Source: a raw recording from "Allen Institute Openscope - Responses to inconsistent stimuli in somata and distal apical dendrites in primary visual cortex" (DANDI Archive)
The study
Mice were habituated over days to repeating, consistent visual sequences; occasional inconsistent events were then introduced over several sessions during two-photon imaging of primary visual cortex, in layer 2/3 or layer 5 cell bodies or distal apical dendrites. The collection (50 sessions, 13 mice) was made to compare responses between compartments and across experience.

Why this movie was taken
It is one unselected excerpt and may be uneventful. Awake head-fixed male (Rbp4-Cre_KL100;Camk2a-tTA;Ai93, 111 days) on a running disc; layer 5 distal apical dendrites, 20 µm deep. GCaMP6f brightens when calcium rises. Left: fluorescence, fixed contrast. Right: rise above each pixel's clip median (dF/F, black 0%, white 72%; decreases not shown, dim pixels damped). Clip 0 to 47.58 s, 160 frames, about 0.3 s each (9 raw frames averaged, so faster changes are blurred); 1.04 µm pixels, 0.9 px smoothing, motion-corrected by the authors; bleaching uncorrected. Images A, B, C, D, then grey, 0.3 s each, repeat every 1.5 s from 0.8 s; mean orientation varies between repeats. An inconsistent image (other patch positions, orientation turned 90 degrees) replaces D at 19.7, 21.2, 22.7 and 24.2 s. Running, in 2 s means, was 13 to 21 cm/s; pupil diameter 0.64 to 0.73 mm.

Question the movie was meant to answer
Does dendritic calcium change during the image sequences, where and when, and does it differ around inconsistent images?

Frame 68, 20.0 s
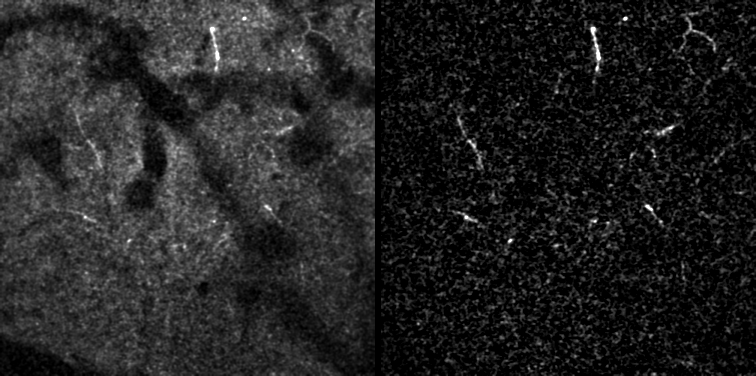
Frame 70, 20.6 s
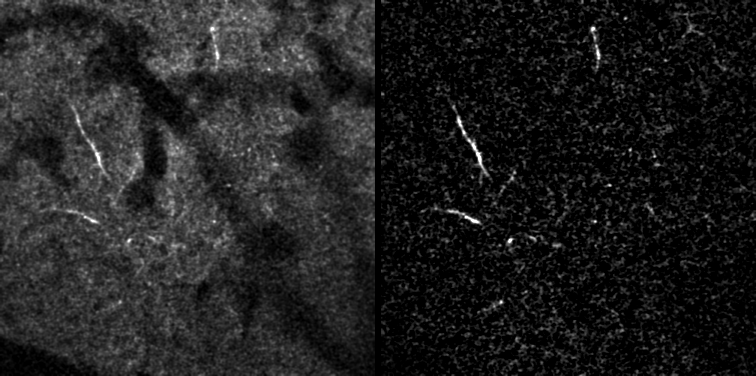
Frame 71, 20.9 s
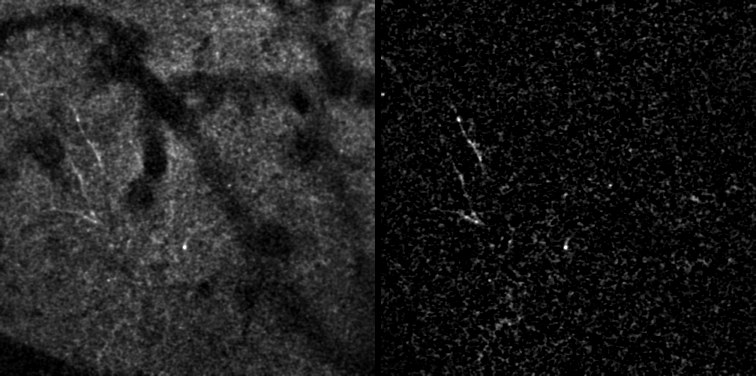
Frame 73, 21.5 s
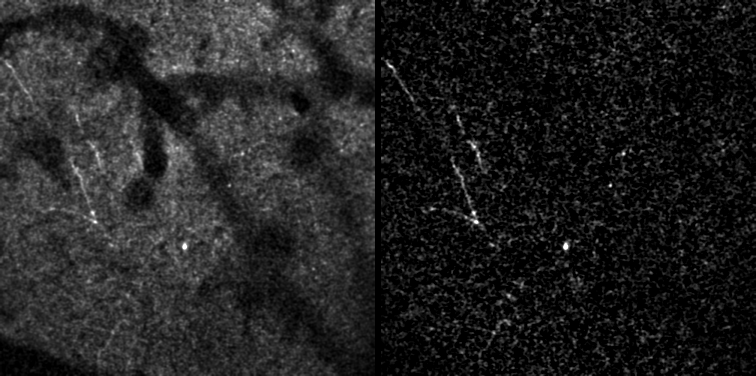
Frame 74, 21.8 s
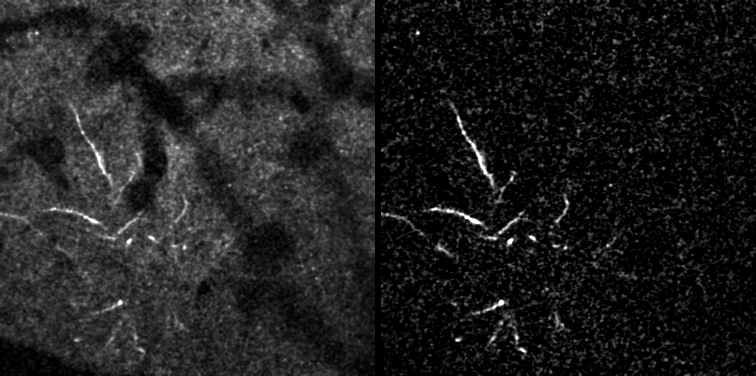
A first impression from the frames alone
Some thin beaded processes may be layer 5 axons rather than tuft dendrites. Seen: a thin, nearly straight, beaded process about 200 µm long is active at 21.2 to 21.5 s. It crosses thicker, smoother active dendrites and has a different time course. Other beaded chains and shaftless spots recur elsewhere. Established: Rbp4-Cre marks layer 5 neurons across cortical areas, and some layer 5 cells send axons into layer 1. Inference: part of the signal read as tuft calcium could be presynaptic calcium in local or feedback axons, which would change the meaning of a dendritic surprise signal. A thin distal dendrite is still quite possible.

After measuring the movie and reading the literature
Thin process looks like its neighbours, identity unproven
A long straight fibre that lit up once in mouse visual cortex is about as wide and as beaded as other active fibres around it and lit together with branched pieces nearby, so an ordinary dendrite branch is the likelier reading, although one event in one blurred plane cannot rule out an axon.

First, what cannot be done: spines, boutons and a parent trunk are not resolvable in a single plane at 1.04 µm, and no V1-only label was deposited. The identity of the process is therefore untested. What can be tested is whether the features offered as axonal set it apart.

Layer 1 contains layer 5 tufts and axons, and in Rbp4-Cre mice either could carry GCaMP, so the question is fair. The event is real: a nearly straight process, 187 µm long in the field, brightens once, over frames 71-73 (z=29), three times above the best of 2,000 random lines. It fires between two peaks of its neighbours, so it is a separate unit.

It is not an outlier. Among 25 other active processes in the movie, 6 and 10 are narrower than its two pieces and 13 and 11 are more beaded. Against the two processes it runs beside, matched for brightness, it measures 3.2-3.5 against 3.3-3.8 µm. It is slightly on the narrow side, and its upper piece has the strongest repeatable beading of four stretches; both count mildly for an axon. Blur and display clipping limit the comparison and made neighbours look thicker.

It is not alone. Twelve clusters off the process share its peak frame; nine of them form a spot beyond its end and a forked group leading to the lower edge, and follow its time course (r 0.76-0.94), not that of the neighbouring dendrite (0.06-0.36). Three lie elsewhere. The chains at 8.1 and 13.5 s are partly one set seen twice: 15 of 20 pieces recur, but 10 of 23 the other way. Scattered pieces that light together are expected of a tuft crossing a thin plane, and layer 5 tuft siblings in V1 are highly synchronous. A branched axon would be synchronous too, the set rests on one event, and the gap before the fork is unsignalled.

I put a tuft branch at about 70%, an axon at about 20%, and the rest on coincidence of different cells. Same-mouse session 2 shows no clear reactivation, but the neighbours are missing as well.

No claim about surprise follows: the process fired at 1 of 4 inconsistent images, starting about as or before that image appeared.

The source passages I read do not raise axonal contamination. The caution itself is published: tuft studies exclude layer 1 axons (PMC13537764) or warn of them (PMC6974354), and Rbp4 layer 1 label has been called axonal or dendritic. Nothing beyond one unidentified process is left as new.

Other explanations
(1) Layer 5 axon, local or feedback, about 20%. For: Rbp4-Cre labels intratelencephalic and pyramidal-tract cells, and its layer 1 label is called axonal or dendritic (PMC11469677); long straight course; an axon's branches would also be synchronous. Against: no outlying thinness or beading in 25. Decay does not decide: 0.54 per 0.3 s frame, others 0.81, 0.65, 0.54.
(2) Process and fork from different cells coinciding, about 10%; it says nothing about axon or dendrite. For: single event, unsignalled gap, other cells active within 1 s. Against: 9 of 9 grouped clusters share the peak frame.
(3) Motion, averaging, display or splice creating the process, under 2%: a local three-frame rise with no line of this strength among 2,000 placements.
(4) Shaftless spots as boutons: steeply crossing dendrites give the same spots; undecidable. Static bright beads in other3 gave no transients.

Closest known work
Nearest: PMC13537764 (opened): frontal layer 5 tuft imaging that excludes ROIs corresponding to layer 1 axons and labels ET cells selectively. Same concern; differs in area, label, indicator.
PMC6974354 (opened): V1 layer 5 tufts, sparse label, reconstructions; warns of contamination from other cells' axons or dendrites; reports synchronous siblings.
PMC11469677 (opened): Rbp4-Cre layer 1 label 'likely of axonal or dendritic origin'; somatosensory, anatomy only.
PMC7647397 (opened): same line in V1; GCaMP outside somatic layers presumed dendrites and axons; laminar profiles.
PMC6664352 (abstract only): review of calcium signals by compartment.
Left as new: only the description of one unidentified process in this excerpt; no demonstrated axon.

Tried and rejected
Unmatched width comparison, 3.4 against 3.7-3.9 µm, favoured 'thin'; not kept because amplitude and clipping differed. Width against two neighbours only: replaced by 25 processes. Reproducible beading: short right-hand stretch gave a meaningless negative covariance. Decay: overlapping. Session matching: positive controls absent too. Whole-frame correlation of frames 28 and 46 only 0.039 (null -0.041 to 0.023), replaced by piece counts. At a looser threshold the recurrence is less clean: 16 of 56, next frames 12. Straight-line score: process 0.82, a neighbour 0.95, so straightness is not distinctive. Spines or boutons: unresolvable, no z-stack.
Could processing cause it? Averaging nine frames and 0.9 px smoothing (plus 75% resizing) blur width, beads and onset and could hide a thin beaded axon; the fixed contrast clips bright dendrites (10-29% of pixels at amplitude >130), exaggerating the contrast between thin and thick. The median baseline hides steady fluorescence. The 48 s excerpt limits the process to one event. These can create the impression of a thin process, not the process.

